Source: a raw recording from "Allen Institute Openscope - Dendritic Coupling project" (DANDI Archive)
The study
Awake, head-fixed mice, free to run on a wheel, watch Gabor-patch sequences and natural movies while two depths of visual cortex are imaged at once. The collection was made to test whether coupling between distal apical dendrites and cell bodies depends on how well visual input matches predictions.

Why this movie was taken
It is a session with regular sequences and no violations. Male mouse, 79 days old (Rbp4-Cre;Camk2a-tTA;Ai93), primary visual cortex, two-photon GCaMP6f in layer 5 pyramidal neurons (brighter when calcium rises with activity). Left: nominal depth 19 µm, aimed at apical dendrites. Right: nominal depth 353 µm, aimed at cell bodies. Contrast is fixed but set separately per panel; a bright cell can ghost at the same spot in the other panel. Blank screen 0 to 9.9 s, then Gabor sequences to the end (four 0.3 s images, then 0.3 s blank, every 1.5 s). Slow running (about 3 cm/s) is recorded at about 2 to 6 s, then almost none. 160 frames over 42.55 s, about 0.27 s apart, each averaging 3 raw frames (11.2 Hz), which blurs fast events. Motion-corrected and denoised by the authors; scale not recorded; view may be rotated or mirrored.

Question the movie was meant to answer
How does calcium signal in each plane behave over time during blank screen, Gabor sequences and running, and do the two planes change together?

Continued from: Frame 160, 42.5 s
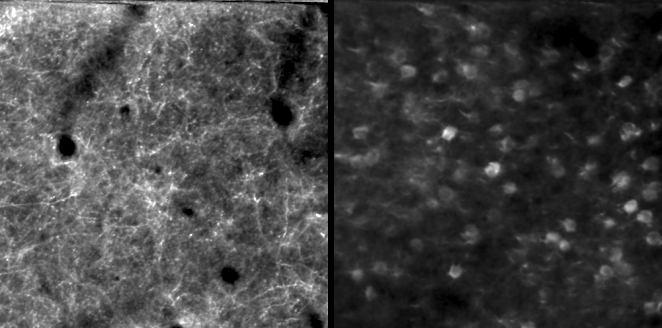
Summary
Layer 5 pyramidal neurons gather feedforward and local input near the soma and largely feedback input in the apical tuft. Other studies show that back-propagating spikes and dendritic calcium spikes link the two. Here GCaMP6f reports brief, sparse events on top of a diffuse neuropil signal that varies by a few percent.

On the blank screen, one soma flared at 2.4 s, and both planes burst together at 5.4 s, late in the slow run. Staggered events followed. Within half a second of the first Gabor onset, the neuropil rose across both planes (almost 5% in the tuft plane, 3% in the deep plane), with a few strong cells and dendrites. Joint activity returned at 20.1 s. At 23.0 to 23.3 s more than a dozen tuft segments fired with a few deep cells. At 28.9 s at least six deep cells or processes fired with scattered tufts. One mid-field soma flared at 31.0 and 34.5 s. Tuft dendrites fired in turn from about 35 s, and a last broad rise from 42.0 s was still growing at the end. Many elements returned: one soma fired at 2.4, 8.8, 14.2 and 42.0 s. Tuft signals usually vanished within a second, while somatic signals often lasted for several.

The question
The planes do change together at the population level: their field-average signals correlate at 0.85, on the blank screen as well as during sequences. Some of this could be light bleeding between panels, but the 5.4 s rise was proportionally larger in the deep plane, which bleed-through from the tufts cannot explain. Strong individual events are more independent; the tuft dendrite at 36.7 s had no active soma in view. Compartments commonly separate during decay (21.1, 23.5 s).

Sequence drive is weak but present in the neuropil. After the first onset, the tuft-plane average still rose and fell by about half a percent at the 1.5 s repeat period, highest about 0.8 s after onset (about 3% of random surrogate traces matched it). Of three other Gabor recordings checked, two showed a rise in both planes at the first onset, one of them in this same mouse as it began to run; the third did not. Single cells were not reliably locked: 30.0 to 30.5 s brought little, and the 23.3 s peak fell in a blank. Running cannot be judged from one slow bout.

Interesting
First, one tuft set, a pair of central forks and a segment beside a vessel, fired at 14.7, 23.3 and 41.2 s, and one edge soma rose on exactly those occasions (correlation 0.89; at most 0.43 when the traces were shifted in time). Another soma rose with a group of mid-field segments at 17.9, 20.1, 21.4, 26.0 and 28.9 to 29.2 s. Both groups lie away from the somata's ghosts. They may be parts of single neurons, or different cells with common input. The star-shaped cell, though nearer the forks, joined only at 23.3 s. A z-stack tracing each tuft to its soma would decide.

Second, whole branches lit up without an active soma in view, as at 7.2 and 36.7 s. In mouse V1, almost all tuft events are also seen at the soma and branch-specific events are rare (PMC6974354), so cell bodies outside the imaged plane are the likeliest explanation; local regenerative events remain possible. Sparse labelling and faster imaging would test this.

Third, widespread tuft firing at 23.0 to 23.3 s occurred with almost no running. It could reflect shared feedback or neuromodulatory input. Abnormal synchrony is less likely: it was absent in 11 mice of this genotype with normal Cre control, but present in 4 of 4 that had lost it through germline recombination (PMC5604087). Pupil tracking, local field potentials and many trials would separate these.

